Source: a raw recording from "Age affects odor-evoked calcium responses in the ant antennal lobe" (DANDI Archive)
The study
The authors image odour-evoked calcium signals in the antennal lobe of living clonal raider ants (Ooceraea biroi), about two weeks old (nurse-like) or two months old (forager-like), and ask whether odour coding differs with age. Ants receive five general odorants, two alarm pheromones or paraffin oil solvent; odours are at 3% or 48%.

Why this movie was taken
It is one recording of many in that comparison, not chosen for what it shows. A 60-day-old worker (clonal line B; ie1-DsRed, ObirOrco-QF2, 15xQUAS-GCaMP6s) is given 48% 4-methyl-3-heptanone, an alarm pheromone, triggered from 2.4 to 7.4 s. GCaMP6s reports calcium in Orco-positive olfactory sensory axons in the glomeruli. Right antennal lobe, two-photon; up is lateral, right is anterior, though the picture may be rotated or mirrored. Top: mean of 4 planes, 25-70 µm deep; bottom: mean of 4 planes, 85-130 µm deep. Left: fluorescence; right: dF/F against the first 3 volumes (dark grey no change, brighter a rise, black a fall). 40 volumes, 1.21 s apart, 0 to 47.18 s; pixels 0.385 µm. Only 8 of 33 planes are used, so some glomeruli are missed. Planes are aligned in x and y only; depth shifts can give flicker or mottling, and bleaching slow dimming.

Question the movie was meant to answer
Does calcium change in the antennal lobe around this odour stimulus, and if so where, when and in which direction?

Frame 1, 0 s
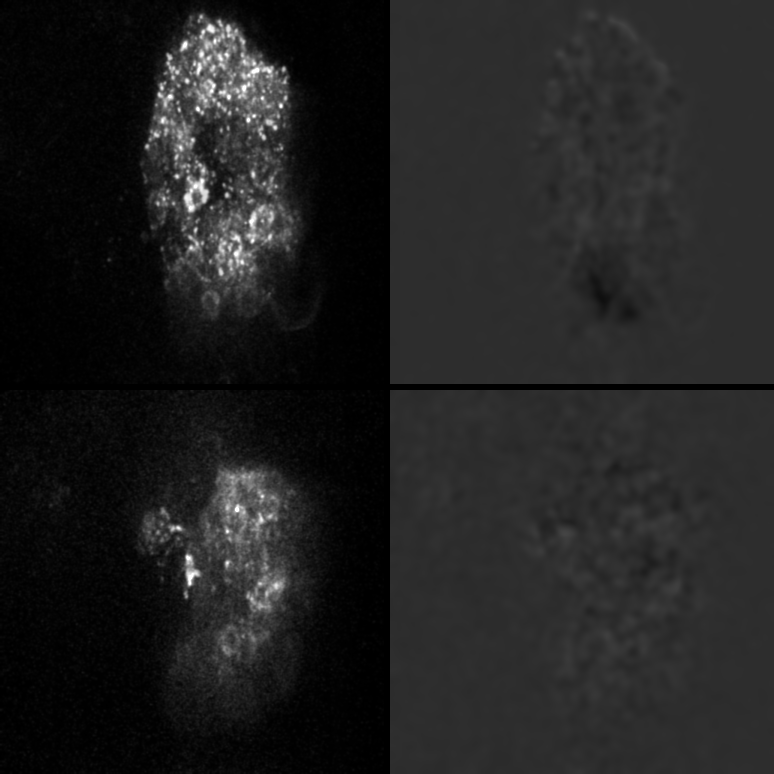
The antennal lobe is the ant's first olfactory relay. Sensory neurons in the antenna, each generally thought to express one odorant receptor with the co-receptor Orco, send axons into glomeruli, where they synapse onto projection neurons and local interneurons. Odour binding opens the Orco-containing channels, and spikes reaching the terminals admit calcium through voltage-gated channels; GCaMP6s reports that presynaptic calcium, not the output of the lobe. The experiment asks which axon populations in this 60-day-old worker respond to a concentrated alarm pheromone.

The axons are at or near rest, with the odour trigger still 2.4 s away. Resting GCaMP6s fluorescence outlines a densely innervated lobe: punctate, probably terminal-rich neuropil and ring-like glomerular rims in the superficial planes, and dimmer neuropil with a small separate cluster deeper. This brightness mixes reporter level with calcium, so it does not rank activity.

Most of the lobe shows only faint mottling in dF/F, but one superficial patch near the medial end lies below baseline. Because baseline averages the first three volumes, the axons there must be brighter in the next one or two. The third volume starts about when the trigger opens, so an early odour response may already be included; spontaneous activity or a depth shift is also possible.

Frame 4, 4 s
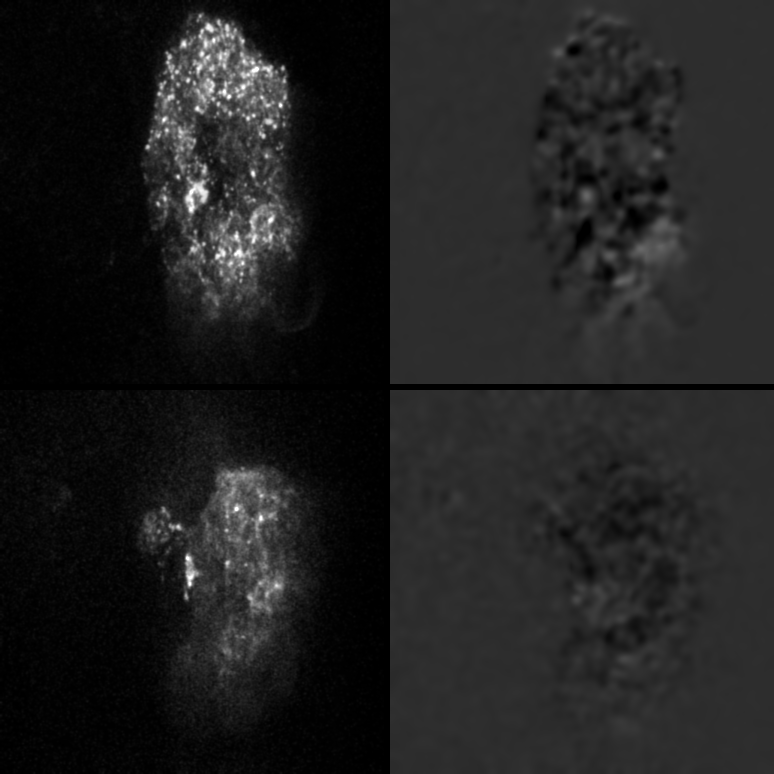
About 1.2 s after the trigger, one axon population may be starting to respond, but movement of the brain in depth probably explains most of the change. In the superficial planes, a coherent patch rises above baseline at the anterior edge of the medial half, over and just medial to a ring-like glomerulus. If real, this is calcium entering the terminals of one or a few receptor types as they fire. It needs to persist to be convincing.

Elsewhere, rises and falls are finely interleaved across the superficial lobe, and the small medial glomerular rims lose their outlines. A ring in the deeper planes also fades, alongside mild patchy dimming. Such mixed changes fit a different optical section better than widespread inhibition of sensory axons. The pheromone may have made the ant move, but that is a guess.

The medial patch that was low at 0 s had already recovered by 1.2 s, before the trigger, so an odour response does not explain it.

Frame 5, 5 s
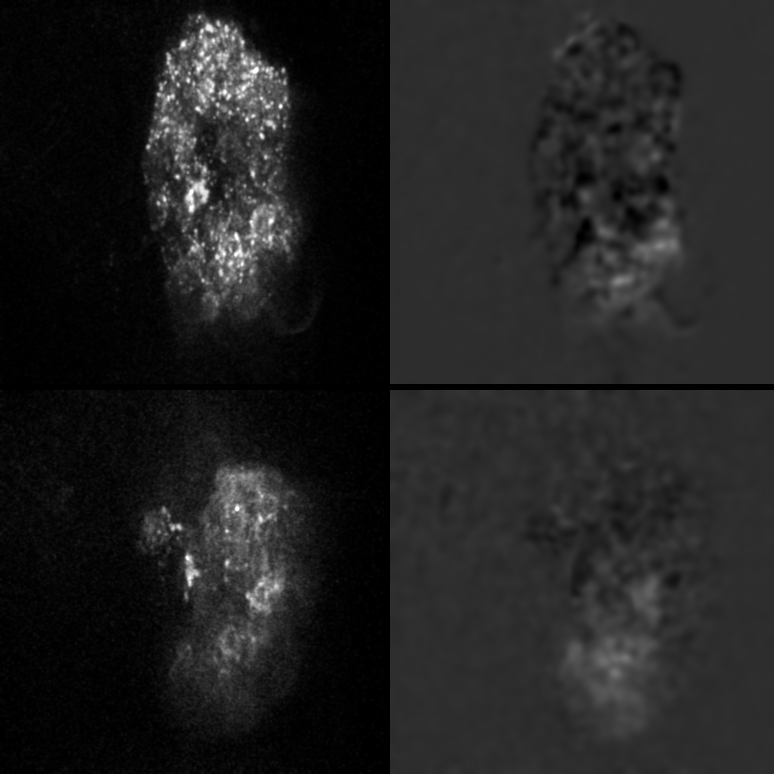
Sensory axons feeding one deep glomerulus near the anterior edge are probably beginning to take in calcium, about 2.4 s after the trigger. Its terminals, at or below baseline one volume ago, are now about 20% above it. That would fit the delay for odour to reach the antenna, then spikes and GCaMP6s to build up, but one weak volume is not proof.

The broader brightening is less convincing. Diffuse deep medial neuropil rises by about as much, the superficial anterior-edge patch strengthens to about 25%, and a patchy rise spreads across the superficial medial end. In the same ant given ethanol, the deep medial neuropil and the superficial medial tip brighten in the same way at this time, so brain movement, not recruitment of several receptor types by the pheromone, is the likelier cause. The deep medial ring that faded at 4 s is visible again and mixed falls remain across the superficial lobe, which also fits a shifting depth or tilt. The lateral half shows no coherent rise, which argues against uniform activation of all Orco axons.

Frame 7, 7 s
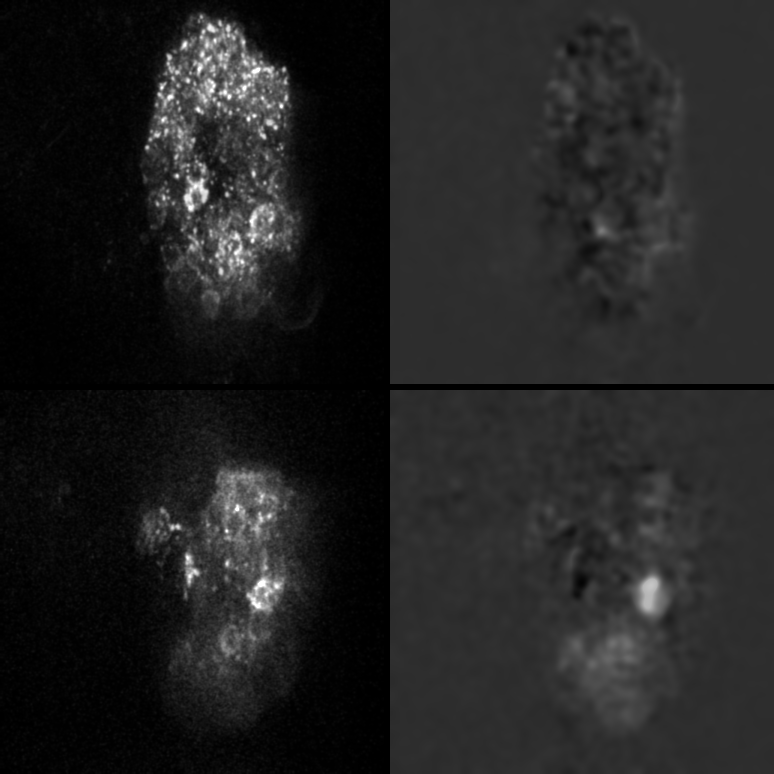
Sensory axons converging on one deep glomerulus near the anterior edge are now loading with calcium, the clearest odour response so far. Its weak rise at 5 s, about 20%, becomes compact and strong by 6 s, about 50%, and reaches about 85% by 7 s, just before the trigger closes, and its ring is plainly brighter in raw fluorescence. Growth over three volumes while neighbouring tissue fluctuates is hard to explain by movement alone. Probably one receptor type, which this glomerulus collects, is firing throughout odour delivery; slow GCaMP6s also sums calcium from successive spikes, which may add to the gradual climb.

The superficial medial rise and most of the anterior-edge patch have gone as small glomerular outlines return, fitting a depth shift. The diffuse deep medial rise nearly vanished at 6 s and returned at 7 s, which also fits movement better than a building response.

A second population may be starting: neuropil farther lateral along the deep anterior edge is about 15% above baseline, and a few superficial terminals near the posterolateral edge brighten slightly. Both are too weak to count yet.

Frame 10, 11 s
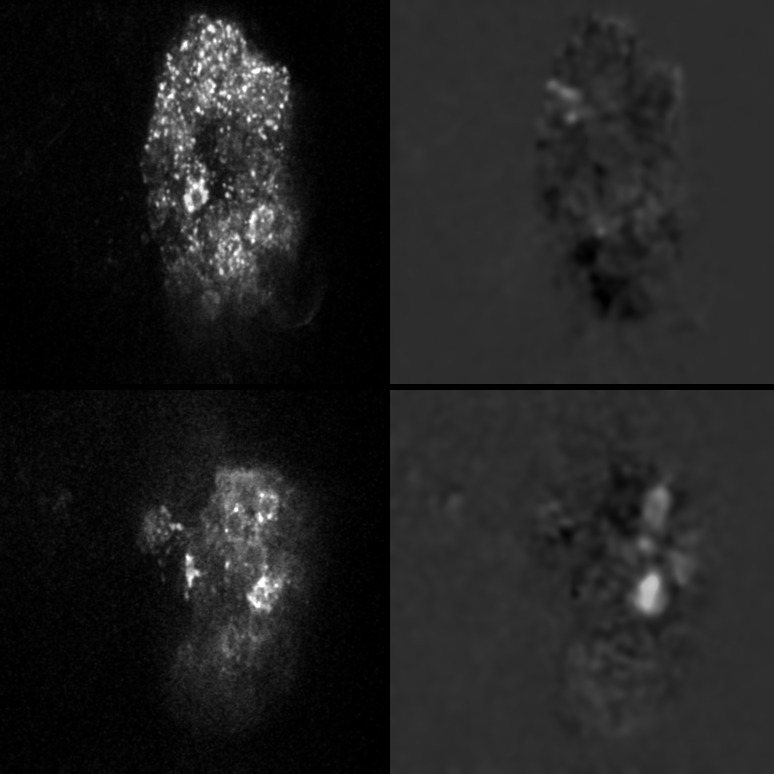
Calcium in the strongly responding axons stays high almost 4 s after the trigger closes, and a second deep glomerulus now joins them. The first glomerulus peaked near 110% at 8 s, about a second after closing, and is still about 90% above baseline. Odour probably lingers around the antenna and keeps the axons firing, with slow calcium clearance and GCaMP6s decay adding to the plateau.

The second glomerulus, farther lateral along the anterior edge, climbs gradually from about 20% at 8 s to about 30% at 11 s, becoming compact by 10 s with a brighter rim in raw fluorescence. This probably marks a second receptor type recruited more weakly and slowly. Weaker patches between and anterior to the two are tentative.

A few superficial terminals near the posterolateral edge have also stayed 20 to 35% above baseline since 8 s while tissue around them changed little. They may be a weak third response, though small bright terminals are easily moved in depth. The diffuse deep medial rise has faded, which favours movement. The deepening fall at the superficial medial end could also be a depth shift and does not establish inhibition.

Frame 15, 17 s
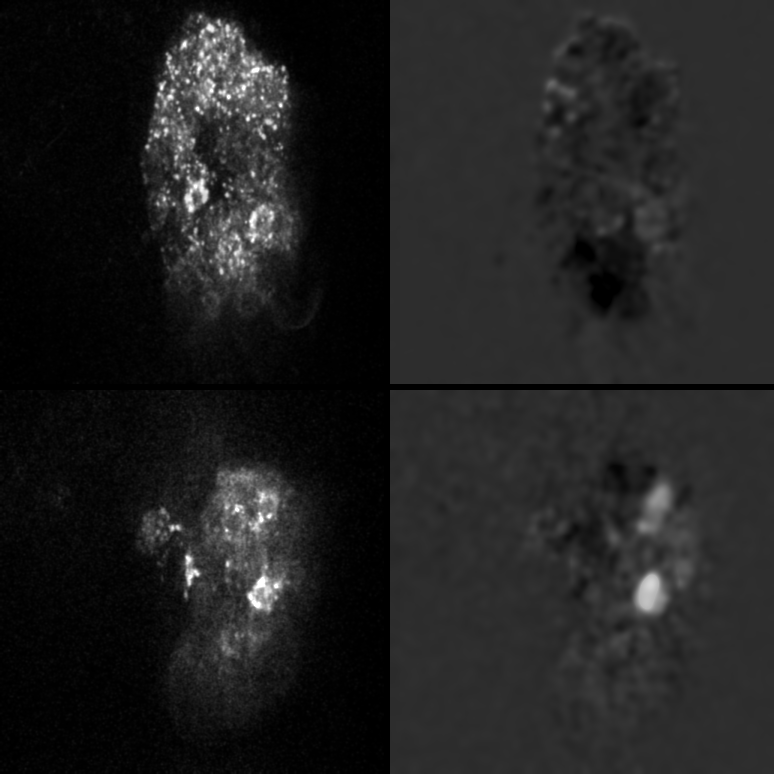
The responding axons still hold calcium high almost 10 s after the trigger closes, and both populations have climbed further. The more medial deep glomerulus rises from about 90% above baseline at 11 s to about 120% at 17 s, and the more lateral one from about 30% to 46%. GCaMP6s decay alone usually takes only a few seconds, so a signal still growing this late probably needs continued calcium entry, with axons firing to lingering odour or through persistent receptor activation. In flies, odour-evoked calcium in sensory axons can also outlast the stimulus [PMC5960692]. Slow calcium clearance would prolong a response but could not by itself make it grow.

The weaker patch anterior to the two stays near 20% in every volume, making a low-level response there credible; a similar patch rises in another trial of this ant with the same odour, not with ethanol. The small spot between them blurs into the medial end of the second glomerulus and cannot be assigned to its own receptor type.

The superficial medial end goes from a fall to a brief rise at its tip at 15 s, then to its deepest fall so far at 17 s, when deep medial neuropil brightens slightly. Such reversals favour movement over inhibition; the two strong glomeruli do not follow them.

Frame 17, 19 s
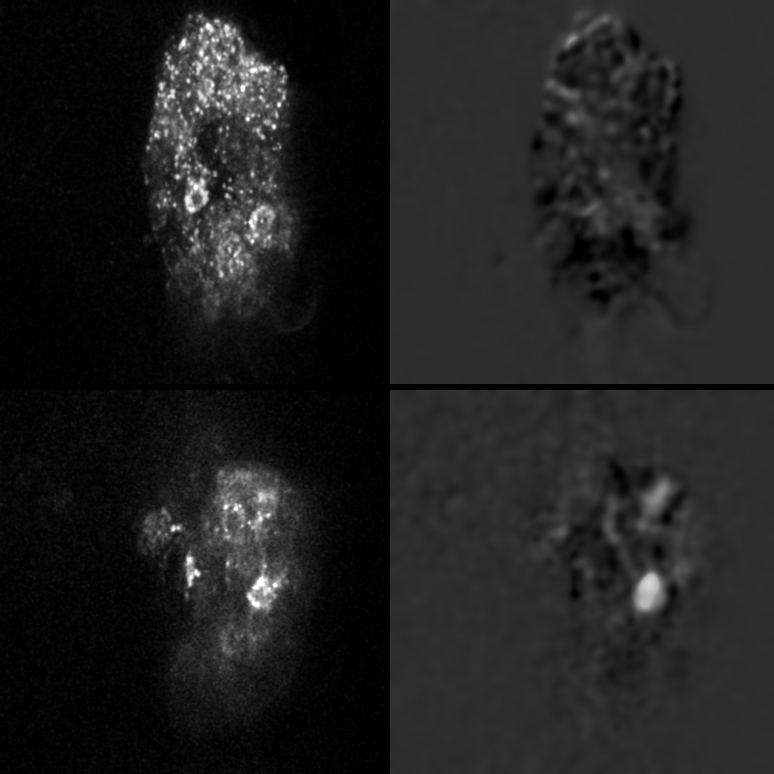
The two responding axon populations still hold calcium above baseline, but tissue displacement now clouds the second. In the more medial deep glomerulus, calcium stays near 120% with no decay almost 12 s after the trigger closes, so its axons are probably still being driven. The more lateral glomerulus drops from about 46% at 17 s to about 30% at 18 s and does not fall further at 19 s. A single step is unlike falling drive or calcium clearance, which should continue; fresh dark borders beside it and a dark strip along the deep posterior bundle appear in the same volume, so the tissue has probably shifted. The patch anterior to them fades slightly.

The brain is probably moving again: by 19 s fine rises and falls cover the superficial lobe and its edges, and the small medial rims lose their outlines. At 18 s superficial and deep medial neuropil are both below baseline, unlike the opposite change at 17 s; a tilt or more complex movement is likelier than a simple depth shift, and inhibition remains unsupported.

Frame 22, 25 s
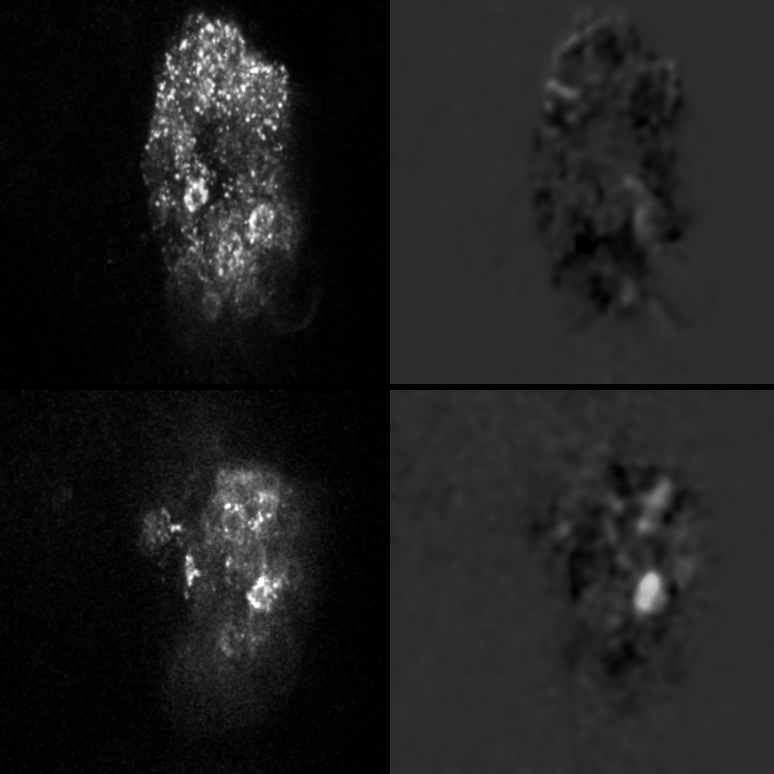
The axons of the more medial deep glomerulus still hold calcium high about 18 s after the trigger closes, at about 105 to 115% above baseline with no clear decay. This is far longer than GCaMP6s alone should take to fall, so these axons are probably still firing to odour that remains near the antenna or on its receptors, although slow calcium clearance is not excluded.

The more lateral glomerulus also stays about 30 to 35% above baseline in every volume, so its drop at 18 s was a step and not the start of a steady decay. Its rise is now narrower and drawn out medially. The weak patch anterior to them fades slowly.

The superficial medial end stays low until 22 s, brightens over the small glomeruli at 23 and 24 s, then loses most of that rise by 25 s. Their rims sharpen in raw fluorescence as they brighten, so the brain has probably shifted in depth, bringing them back into the imaged planes; a brief calcium rise is less likely.

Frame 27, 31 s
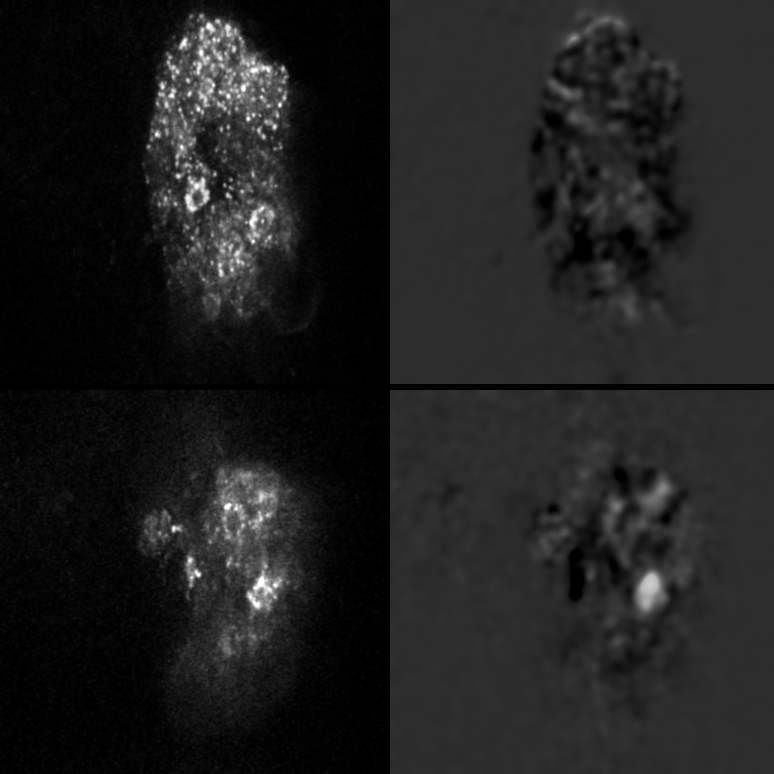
The axons of the more medial deep glomerulus still hold calcium about 100% above baseline some 24 s after the trigger closes. Their rise stays compact in every volume, with only a slight weakening since 17 s that bleaching of the reporter could explain. The more lateral glomerulus also remains above baseline but has slipped from about 30% to 25%, little more than half its 17 s peak. The first population probably still has calcium entry, driven by lingering pheromone or persistent receptor activation; drive to the second may be falling, although bleaching and movement also lower it.

The deep fall along the elongated bright bundle near the posterior edge is probably displacement rather than inhibition. It came and went from 18 s, and deepens and stays from 27 s, as a sharp strip on one side of a structure that has shifted slightly anteriorly in raw fluorescence. In the same ant given ethanol, this bundle brightens late in the recording instead, as expected if it drifts in and out of the imaged planes.

The superficial medial end brightens broadly at 28 s, loses this by 29 s and regains only a small patch. Such brief reversals, amid mixed rises and falls across the superficial lobe, again favour brain movement over recruitment of more axons.

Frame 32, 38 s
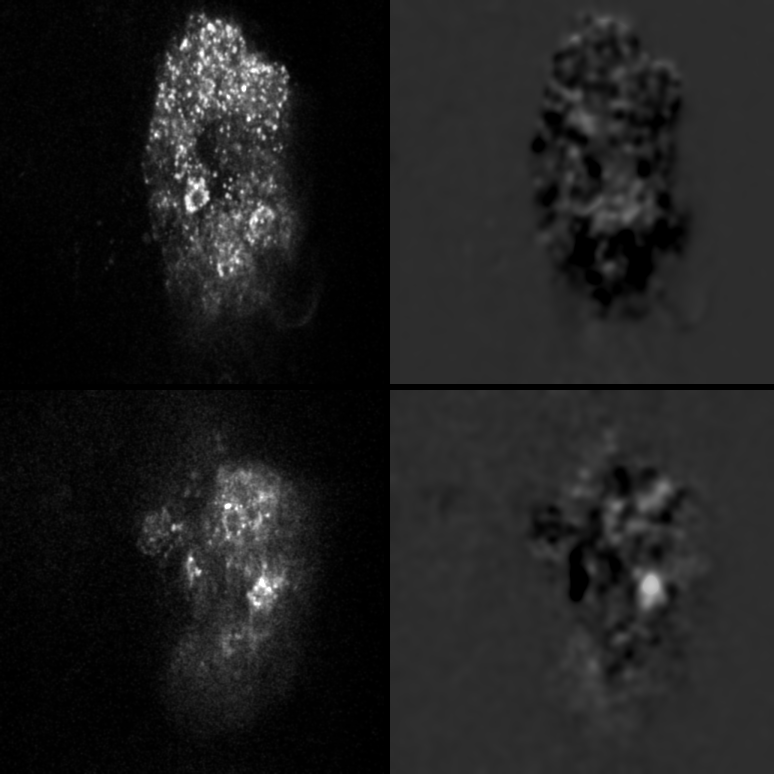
The axons of the more medial deep glomerulus remain well above baseline about 30 s after the trigger closes, but their response may finally be waning. The rise keeps most of its size through 34 s, then shrinks to a smaller core by 38 s, with its medial part dimmer. Falling calcium entry as pheromone clears would explain this, but the centre still stands about 95% above baseline, bleaching lowers it a little and the brain is moving again, so the decline must continue to count as recovery. The more lateral glomerulus holds a modest rise of about 20%, less than half its 17 s peak.

The fall at the superficial medial end is deeper and more extensive from 34 s than in the similar fall at 17 to 22 s. Displacement still explains it better than inhibition: the extreme medial tip brightens at 33 and 36 s and darkens between, small glomerular outlines fade with it, and by 38 s the small posterior deep cluster dims while the dark strip beside the bright bundle widens. Bleaching may add to these falls.

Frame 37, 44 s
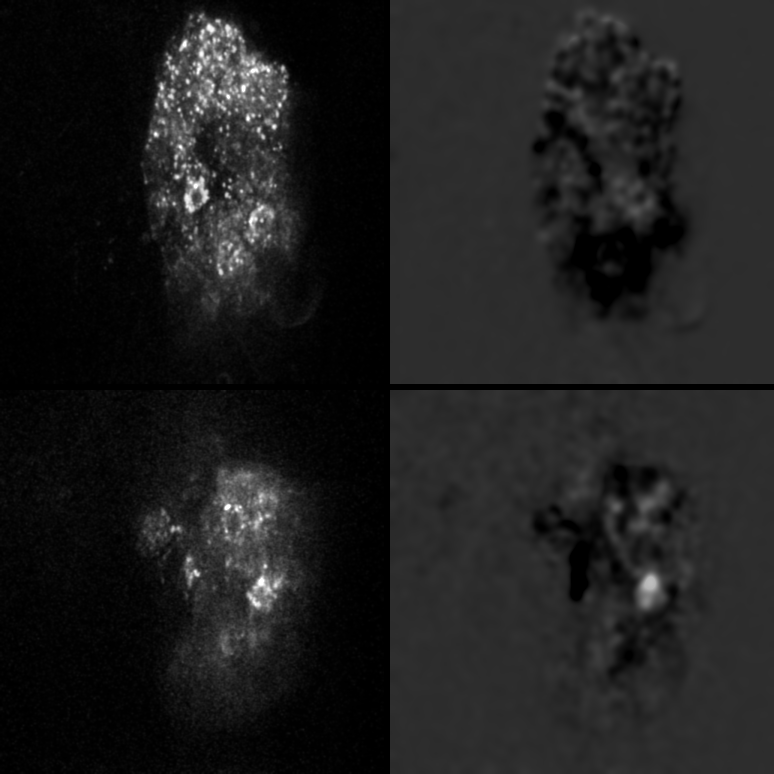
The axons of the more medial deep glomerulus still hold calcium well above baseline about 36 s after the trigger closes, but the signal is slowly falling. It stays at about 85 to 100% through 42 s while its strong area keeps shrinking, then drops to about 75% at 44 s, against about 120% at its 17 to 19 s peak. This is compatible with a partial recovery as pheromone clears. Bleaching accounts for some of it, and the last drop coincides with renewed tissue displacement, so the true rate of decay cannot be given. Some calcium entry probably persists, although very slow clearance cannot be excluded.

The more lateral glomerulus slips from about 20% to 12% and breaks into weaker spots by 44 s.

The superficial medial fall deepens and becomes more uniform by 44 s as a small bright core inside it disappears. The extreme medial tip brightens only at 40 s. That brief reversal and the fixed dark strip beside the deep posterior bundle still suggest a brain that has moved and not fully returned, perhaps with bleaching added, rather than inhibited axons.

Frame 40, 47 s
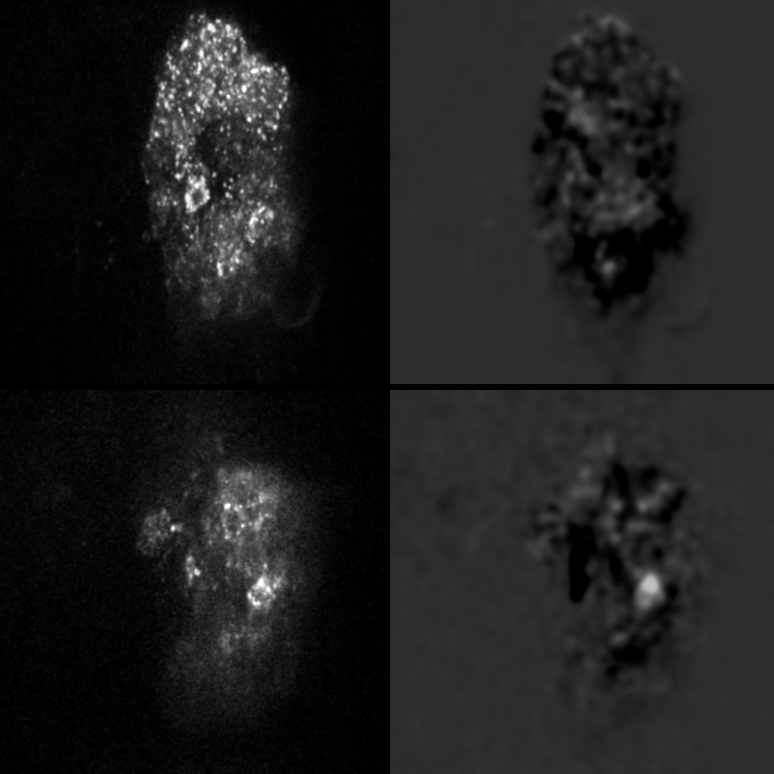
The axons of the more medial deep glomerulus still hold calcium well above baseline almost 40 s after the trigger closes, so the recording ends with at most partial recovery. Their rise sits near 70% at 45 and 46 s and returns to about 80% at 47 s, roughly two thirds of its peak. Bleaching of the reporter explains part of that loss and displacement may explain more, so how far the axons have recovered is uncertain. Continued receptor activation by lingering pheromone remains the likeliest cause of the long response.

The more lateral glomerulus averages only about 5 to 10% above baseline and stays broken into patches among dark spots. Its earlier response is still probable, but movement there prevents reading this as a clean return to rest.

Superficial bands beside the medial fall and near the posterolateral edge brighten through 46 s, then fade, while the fall persists around a returning bright core; the deep dark strip also persists. Movement and bleaching explain these better than inhibition. Overall, the evidence supports one strong, sustained excitatory response, a probable weaker second and a faint patch anterior to them, with most sampled axons showing no convincing response.

